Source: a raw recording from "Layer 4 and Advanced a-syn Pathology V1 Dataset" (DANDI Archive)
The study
Alpha-synuclein preformed fibrils, which seed Lewy-like aggregates, were injected into mouse primary visual cortex (V1), and neuronal calcium was imaged there in vivo months later, in layer 4 and at an advanced stage of pathology.

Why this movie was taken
It is one of many recordings, collected to follow V1 activity; nobody chose it for what it shows. Live Thy1-jRGECO1a mouse 1235, 12 months after injection; fibrils or control is not stated. Two-photon imaging of jRGECO1a, a red calcium indicator in excitatory neurons that brightens when they fire and does not label aggregates. The run is labelled DG, read as drifting gratings; stimulus times are not stored. Left: fluorescence, fixed contrast. Right: the same field as dF/F over each pixel's 30th percentile in this clip, black 0% to white +37%; fine speckle is noise and embossed edges are tissue motion. The clip is 59.6 s (150 frames, 0.4 s apart), from raw frames 267-866 of 1500 at 10 Hz, 4 averaged per frame, rigidly aligned and smoothed in time and space, so brief events are blurred. Bleaching is not corrected. No scale; the picture may be rotated or mirrored.

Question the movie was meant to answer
Does calcium fluorescence in this V1 field change during a visual stimulation run, and if so where, when and in how many places?

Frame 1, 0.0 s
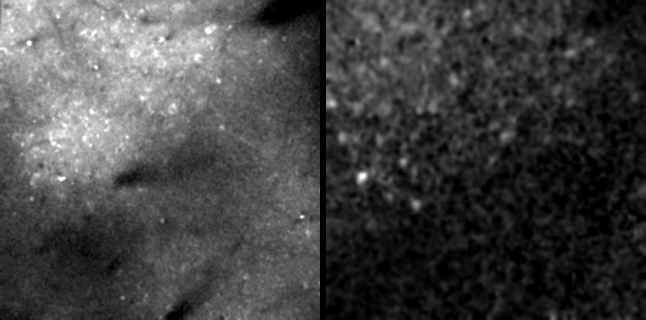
Excitatory neurons of mouse primary visual cortex fill this field with jRGECO1a, in their cell bodies and in the felt of dendrites and axons (neuropil) between them. When such a neuron fires, voltage-gated channels admit calcium, the sensor binds it and brightens within tens of milliseconds, then dims over several hundred as calcium is pumped out, so each transient is a slow proxy for a burst of spikes. In healthy V1, drifting gratings drive sparse subsets of neurons tuned to orientation and direction; the run asks which cells respond here, a year after injection, when any seeded alpha-synuclein pathology would be advanced. Aggregates are unlabelled, and the animal's group is unknown.

Labelled tissue is uneven: one broad area holds bright neuropil and many compact spots, probably small somata or processes, while elongated dark gaps are probably blood vessels or their shadows. At this moment most of the field is near its baseline. One compact site at the margin of the bright area stands well above it, probably an active cell or process, with a few weaker spots nearby. Neuropil in the bright area is slightly raised, which could be shared low-level activity or simply fluorescence not yet bleached. With no stimulus times, none of this can be called a visual response.

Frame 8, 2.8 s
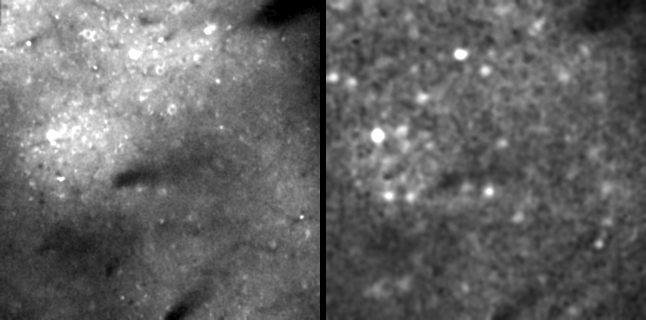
The cortical network swings from a lull into a shared bout of activity. The first active site fades and most of the field falls to its quietest by 1.6 s, as expected when firing stops and calcium is pumped out. Between 2.0 and 2.4 s roughly ten compact sites, probably somata, brighten together, and by 2.8 s neuropil has risen about 15-23% across the field. One cell in the bright patch is already strong at 2.4 s, while another farther off peaks later, at 2.8 s. The earlier site does not rejoin, so a different subset is now recruited.

The neuropil probably sums calcium in many dendrites and axons receiving or carrying common input. Haze over the vessel-like gaps brightens as much as tissue, so the gaps cannot exclude a brightness change; but the permanently bright granules rise only 60-80% as much as the neuropil around them, which favours calcium. This fall and rebound make bleaching a poor explanation for the raised neuropil at 0.0 s. A grating onset could drive such a bout; so could arousal, running or spontaneous synchrony.

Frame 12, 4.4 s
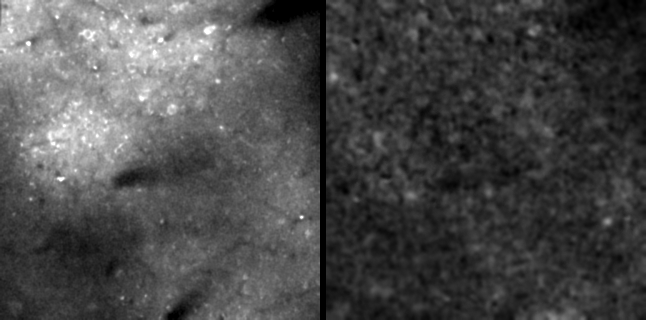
The shared bout is ending: neuropil calcium at 4.4 s has fallen to about half its peak, more than two seconds after the rise began. Most recruited cells hold their calcium through 3.2 s, when a neighbour of the strongest cell and a site near the field's edge brighten further, so recruitment is slightly staggered. The cells then clear calcium at different rates. The late-peaking cell loses most of its signal between 3.2 and 3.6 s, whereas the strongest cell in the bright patch is still raised at 4.0 s and almost gone by 4.4 s. That cell probably fired longer or took in more calcium; its peak is clipped, so the two cannot be separated.

Neuropil outlasts most of the bright cells and fades field-wide rather than cell by cell, consistent with common input being withdrawn. Vessel-like gaps and cell outlines stay in place, making a focus shift less likely. A grating ending could do this, as could a spontaneous bout; regular repeats would favour the stimulus.

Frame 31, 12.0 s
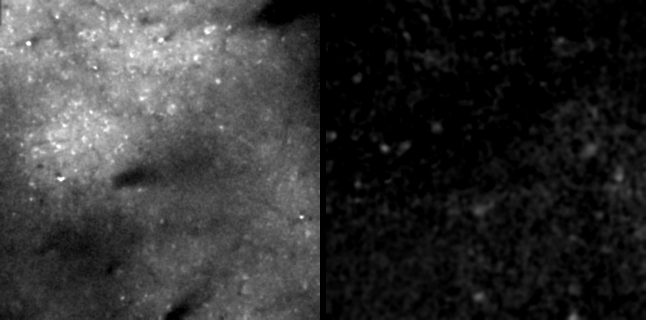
The network alternates between sparse firing and brief shared rises rather than resting. After a lull at about 5 s, one site at the field's edge and another at the bright area's margin stand out from 5.6 s; the second is the site that was active at 0.0 s, so the same cell has fired again. By 6.8 s a different site is active and nearby neuropil is modestly raised. Neuropil then rises about 6-10% across the field at 8.8 s with hardly any strong cells, falls back by 9.6 s, and rises again, to about 10-13%, at 10.4-10.8 s with several compact sites, almost none of them active at 5.6-7.2 s. The 8.8 s rise probably reflects widespread input that made few somata fire strongly.

The second rise is largely over by 12.0 s. Neuropil is lowest in the bright area and slightly higher elsewhere, while a few weak sites remain, so the decline is uneven; common input may be withdrawn at different rates across the tissue. Two shared rises only 2 s apart mean that no simple rhythm can be read from the field as a whole.

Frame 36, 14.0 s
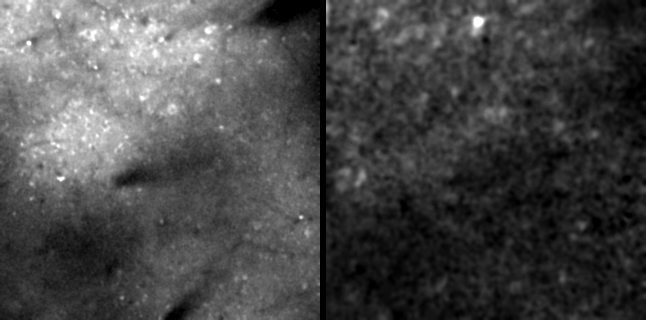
The network stays mostly quiet through 12.4 s, then neuropil calcium rises modestly across the field by 12.8 s, with only a few compact sites active. Recruitment is sequential: one site in the bright tissue near the field's edge brightens at 12.8 s, peaks around 13.2 s and fades, while a close neighbour rises at 13.6 s and is by far the strongest at 14.0 s. These are probably two cells or processes firing in succession. Another site at the bright patch's margin stays raised from 12.8 to 13.6 s.

By 14.0 s neuropil is up about 8-9% in the bright area and 5-6% on the far side, reversing the order at 12.0 s. Local input probably rises more in the bright area; a slight tissue displacement in this interval could exaggerate the difference, but fine outlines change little. Following the last rise by only about 3 s, this one suggests that shared input returns often and unevenly.

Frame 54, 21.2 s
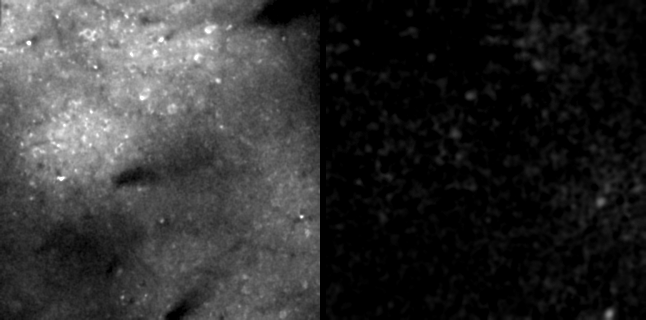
The network produces three shared rises about 2.8 s apart, then drops into a lull. Neuropil calcium first peaks at 14.4 s, up about 10% in the bright area. The margin site that opened the movie fires again with it, and its neighbour outlasts it past 15.2 s; by 16.0-16.4 s activity has passed to a cluster of three sites in the bright tissue. The second rise, peaking at 17.2 s, lifts neuropil 11-16% across the field, exceeded so far only by the first bout. It recruits many weak sites but few strong ones, so common input was probably broad while most somata fired little. It has subsided by 18.8 s.

In the third rise, at 20.0 s, one cell at the bright area's margin is strongly active inside a patch of raised neuropil, suggesting a local group sharing input, with more than a dozen weaker sites elsewhere; a site near the field's edge is active at both 18.8 and 20.0 s. By 21.2 s nearly all have cleared, leaving faint neuropil near that cell and on the far side.

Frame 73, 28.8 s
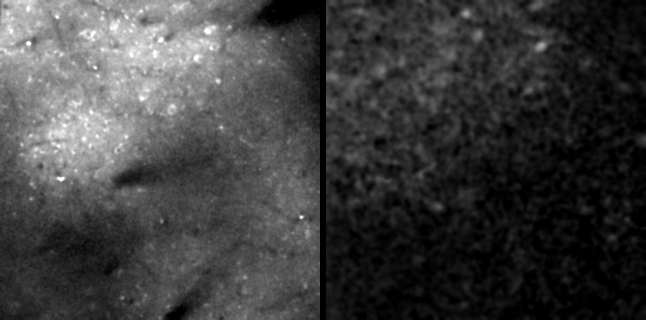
The network sinks into its lowest state so far, produces a brief shared bout, falls back, then begins to recover. Fluorescence keeps falling until 22.8 s, below the level at 21.2 s. The bout begins on the far side by 23.2 s and peaks at 23.6 s, when neuropil calcium is about 10-11% above baseline there but only 3-4% in the bright tissue, with roughly ten compact sites active. One of the strongest was also strong at 16.0 s, so part of the population is used again. All but traces are gone by 24.4 s, so input probably arrived and ended within little more than a second.

The lull persists through 26.4 s. A weak rise then spreads over the field at 26.8-27.2 s with few cells; by 27.6 s two widely separated sites are active, one inside a small patch of raised neuropil, and by 28.8 s neuropil is up about 7% in the bright area but under 2% on the far side. Activity therefore probably shifts between local populations, which a uniform brightness change could not produce. Fluctuating brain state and different gratings fit equally well.

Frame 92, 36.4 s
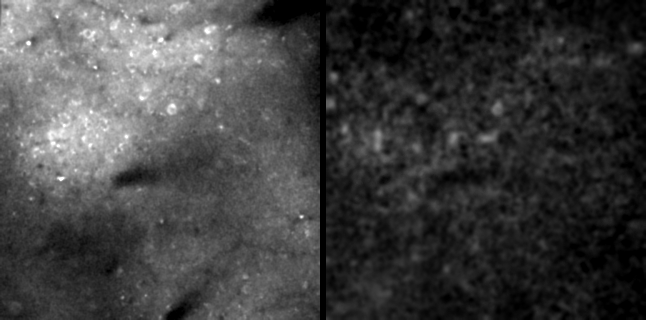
The network cycles twice from a low state into shared activity, recruiting mostly different sites each time but reusing some of its strongest cells. At 30.0 s little is active beyond one site in the bright tissue and a few weak ones. By 31.2 s neuropil has risen and several compact sites are active, the leader being a cell also strong at 16.0 and 23.6 s; at 32.0 s the margin site that opened the movie fires again. By 32.8 s the leading cell is one so bright that it stands out in raw fluorescence. It is the late-peaking cell of the first bout, now probably firing an intense burst. It has cleared by 34.0 s, when nearly the whole field is low.

Neuropil rises again by 34.8-35.2 s, about 6-10% in most tissue and strongly in the bright patch, where one compact cell leads. A ring-shaped cell, clearly a soma with a dim nucleus, stays raised at 36.4 s as neuropil falls. Elongated sites beside a darkened vessel edge then may partly be motion.

The low states include 22.8, 26.0, 28.0, 30.0 and 33.6 s. Several are about 4 s apart, but others are 2 s apart, so a stimulus cycle near 4 s is possible and not yet shown.

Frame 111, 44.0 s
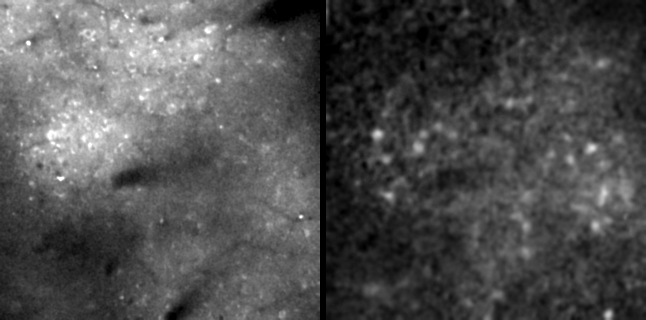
The network passes through two deep lulls separated by one weak bout, then enters strong shared activity that begins on the far side. Nearly the whole field is low from 37.6 to 38.8 s, apart from faint sites mostly in the bright tissue. The weak bout peaks at 39.6 s, with neuropil calcium up about 5% in the bright tissue and 3-4% on the far side, and about a dozen compact sites; it is already fading at 40.0 s, so input was probably widespread but weak. A longer lull follows, deepest at 42.4-42.8 s.

Far-side neuropil and one cell there rise by 43.2 s, while the bright tissue is still below baseline. By 44.0 s neuropil is up about 17% on the far side, 8% in the bright patch and 6% in the tissue near the field's edge, and roughly a dozen sites stand out. Input probably reached the far-side population first, or drove it harder; a focus change or uniform brightening would not readily give this order, and bleaching cannot explain the rebound.

Lulls near 34, 38 and 42 s are about 4 s apart, which suits a repeating stimulus cycle; differing bout strength could reflect grating orientation or arousal.

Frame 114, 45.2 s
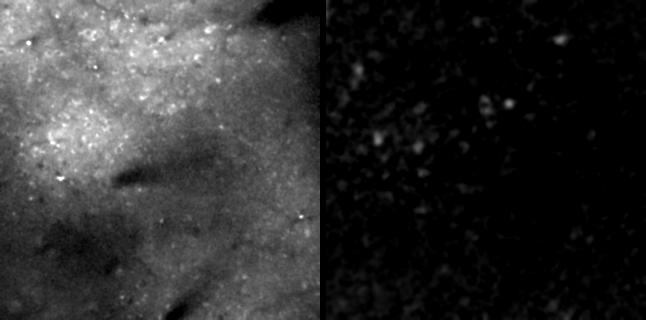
The shared bout passes from broad recruitment to a few strongly active cells, then collapses. Far-side cells are already fading at 44.4 s, while two cells in the bright patch and one nearer the middle of the field brighten sharply. These three probably kept firing, or fired later bursts, as the wider population stopped. One of them is the strongest cell of the first bout, so the same cell can lead bouts some 40 s apart.

Neuropil calcium falls across the field by 44.8 s while those three stay high, the reverse of the first bout, when neuropil outlasted most cells. Common input was probably already waning, leaving large somatic calcium loads to clear. By 45.2 s only dim traces of the three remain, with a faint ring-shaped soma beside the middle one and a few weak sites, and the field is almost back at its floor.

The drop is steep, but fine outlines keep their contrast against the background, so a focus shift is not needed to explain it.

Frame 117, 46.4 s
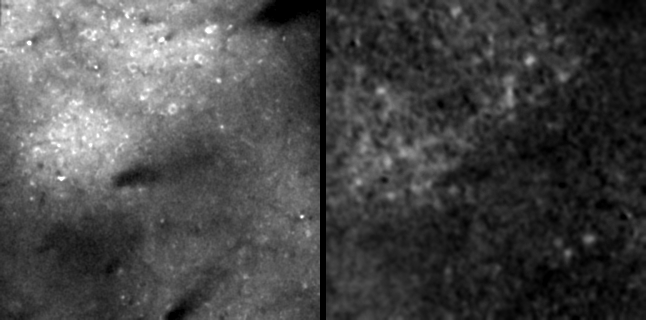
The network completes its collapse, then begins another shared rise. At 45.6 s the last active cells have almost cleared and nearly the whole field is at its floor. By 46.0 s neuropil calcium returns first in the bright patch, and by 46.4 s it is up about 10% there and 4-6% in the middle and far side. Common input is probably returning, now favouring the bright patch and the dimmer tissue beside it, where the 44 s bout had favoured the far side. Few somata yet show strong calcium. On the far side one cell brightens by 46.0 s, before the neuropil around it, and a neighbour joins by 46.4 s, so local firing can begin ahead of the wider rise.

Ring-shaped somata in the bright tissue become clearer in raw fluorescence just as neuropil rises, one without a matching strong dF/F increase. The tissue also moves slightly sideways at this moment, so motion probably adds to some outlines, but it would not by itself lift one territory more than another.

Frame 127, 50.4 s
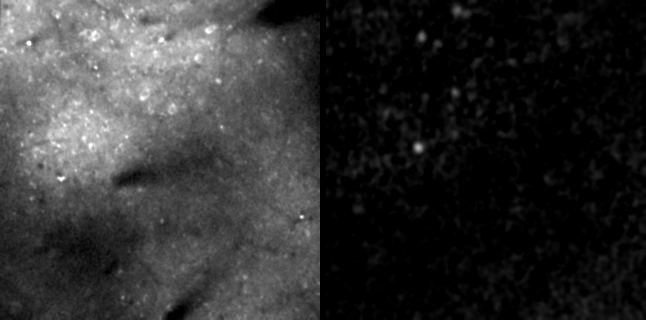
The shared rise at 46.4-46.8 s does not build further: neuropil calcium wanes to a partial lull at 47.6 s, leaving scattered cells raised, among them the ring-shaped soma. A second, modest rise follows by 48.4 s. About half of its sites took part in the rise before it, and its strongest cell, near the field's edge, has mostly cleared by 49.2 s.

Two cells that led the end of the 44 s bout now fire again. The one nearer the middle of the field peaks at 49.2 s. The other, at the bright patch's margin, is already active at 48.4 s, brightens while the neuropil around it falls, peaks near 50.0 s and is still raised at 50.4 s, when almost the whole field is low. Two seconds of signal outlasts a single transient, so it probably fired repeatedly, perhaps driven by its own tuned input. A focus shift that dims the field would not easily brighten one compact cell.

The partial lull at 47.6 s falls between deeper ones at 45.6 and 50.4 s, so field-average calcium is an untidy clock even if a stimulus cycle underlies it.

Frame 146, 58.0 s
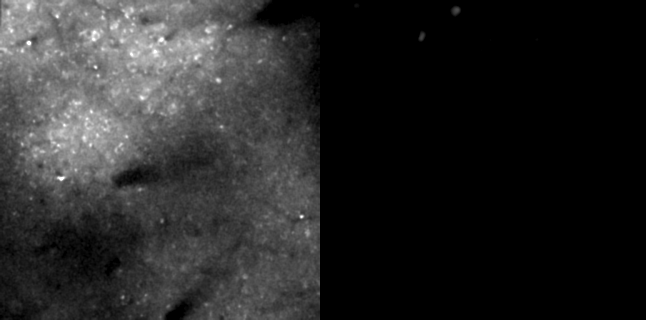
The network builds one more shared bout, produces a weaker one, then falls to its lowest state. The persistently firing cell has nearly cleared by 51.6 s, as neuropil calcium and scattered sites in the bright tissue begin to rise. By 52.4 s neuropil is up about 6-8% in most tissue with over a dozen compact sites; more than a third of the sites were active in the 46-47 s rise, over twice the chance overlap, so a recurring group is called on. Almost all is gone by 54.0 s. Neuropil partly returns at 55.2-55.6 s with fewer strong cells.

At 56.8 s fluorescence is 10-14% below baseline everywhere, and by 58.0 s only two sites stand out, both also raised at 50.4 s. One, near the field's edge, has brightened at 1.6, 18.0, 42.0, 50.0, 54.0 and 58.0 s, intervals close to multiples of 4 s and mostly in lulls. That cell probably fires when the population is quiet, perhaps released or driven by the stimulus's off phase.

Raw fluorescence dims everywhere, but fine outlines stay as distinct against the background as in any bout, so loss of focus is unlikely to explain this low. Slow bleaching may add a few per cent; the rest probably reflects low neuropil calcium.

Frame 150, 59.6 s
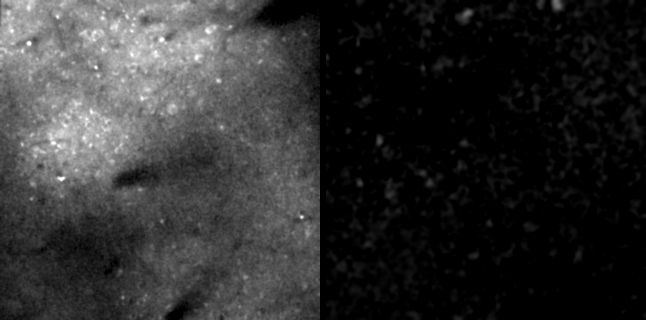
The network climbs slowly out of its lowest state, probably as common input returns. Raw fluorescence has been recovering since about 57.6 s, below the level at which dF/F shows it. Neuropil calcium reaches baseline from 58.8 s, first in the middle of the field, and by 59.2-59.6 s only a few weak compact sites are active, so few somata are strongly recruited before the clip ends. One of the two cells that outlasted the population brightens further at 58.4 s, then clears by 59.2 s as the neuropil rises, which fits firing during quiet periods.

Across the clip, calcium changed repeatedly, in widespread neuropil and in dozens of sites. Membership shifted from bout to bout, but many cells, including the brightest, fired in several bouts. The pattern of active sites resembles itself most at delays of 16 and 32 s, with smaller peaks near other multiples of 4 s, although field-average timing looks irregular. The other gratings recordings of this dataset show the same 4 s spacing and two spontaneous ones do not, so gratings probably drove part of the activity. Arousal and spontaneous synchrony may set the rest, and nothing here indicates synuclein pathology.

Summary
Excitatory neurons in V1 carry jRGECO1a in their somata and in the neuropil of dendrites and axons. Firing admits calcium and brightens the sensor, and the signal falls as calcium is pumped out. Across the minute, the population alternated between low states and shared bouts, in which neuropil rose across much of the field and several to about a dozen compact sites stood out. The strongest neuropil rises peaked near 3, 10.8, 14.4, 17.2, 35.2 and 44 s, with weaker ones between, including 8.8, 20.0, 23.6, 46.8 and 52.4 s. The first lifted neuropil 15-23%. Some bouts favoured one territory: those at 23.6 and 44 s began on the far side, and that at 46 s favoured the bright patch. Membership varied, but strong cells came back: the two leading cells of the first bout led again at 44.8 and 32.8 s. Neuropil outlasted most cells in the first bout, but fell before three strong cells at 44.8 s. The deepest lows came at 22.8, 26.0, 42.8, 54.0 and 56.8 s. Fine outlines kept their contrast in them, so loss of focus is not the main cause; slow bleaching of about 6% may make late lows look deeper.

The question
Yes, calcium fluorescence changes, in neuropil across the field and in well over a hundred compact sites, mostly in and around the bright tissue but also on the far side. Most fired more than once. The best evidence is the rise at 2.0-2.8 s, the intense cell at 32.8 s, and the bout at 43.2-44.8 s, whose spread from the far side no uniform brightness change would give. Stimulus times are missing, so no single response can be assigned to a grating. Yet the pattern of active sites resembles itself most at delays of 16 and 32 s, with smaller peaks near other multiples of 4 s. Three other gratings recordings of the dataset, one from this mouse, show a 4 s spacing, and two spontaneous ones, one from this mouse, do not. A visual origin for part of the activity is therefore likely. Extra lulls 2-3 s apart suggest that arousal or spontaneous synchrony adds to it; neuropil in mouse V1 is known to fluctuate coherently apart from the stimulus (PMC5519560).

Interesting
1. The 16 and 32 s recurrence could mean eight gratings of 4 s each, with the same orientation returning in the opposite direction after 16 s. I am fairly sure of the 4 s spacing, moderately of 16 and 32 s, and guessing at the sequence. The stimulus log, or the same analysis over all 1500 frames, would settle it.

2. Some cells work against the crowd. One site near the field's edge brightened nine times, always at the same phase of the 4 s cycle and mostly as the population fell or lay low; it may be an OFF-type or blank-phase cell, with locked tissue motion the main alternative. Another cell stayed active from 48.4 to 50.4 s as its surroundings quietened. Confidence is fairly high for the phase locking, low for its mechanism. Grey-screen recordings and stimulus timing would test it.

3. A few compact granules, including one at the bright patch's margin, stay intensely bright. Their raw signal is clipped, so constancy cannot be read there, but in dF/F they rise only 60-80% as much as surrounding neuropil in the first bout. Sensor accumulated in lysosomes is likely: it is known in Thy1-jRGECO1a mice (PMC6181368), and such puncta have a brighter baseline and smaller responses (PMC4846379). Lipofuscin or damaged cells remain possible. Multi-wavelength imaging and LAMP1 histology, with phospho-synuclein staining, would help.

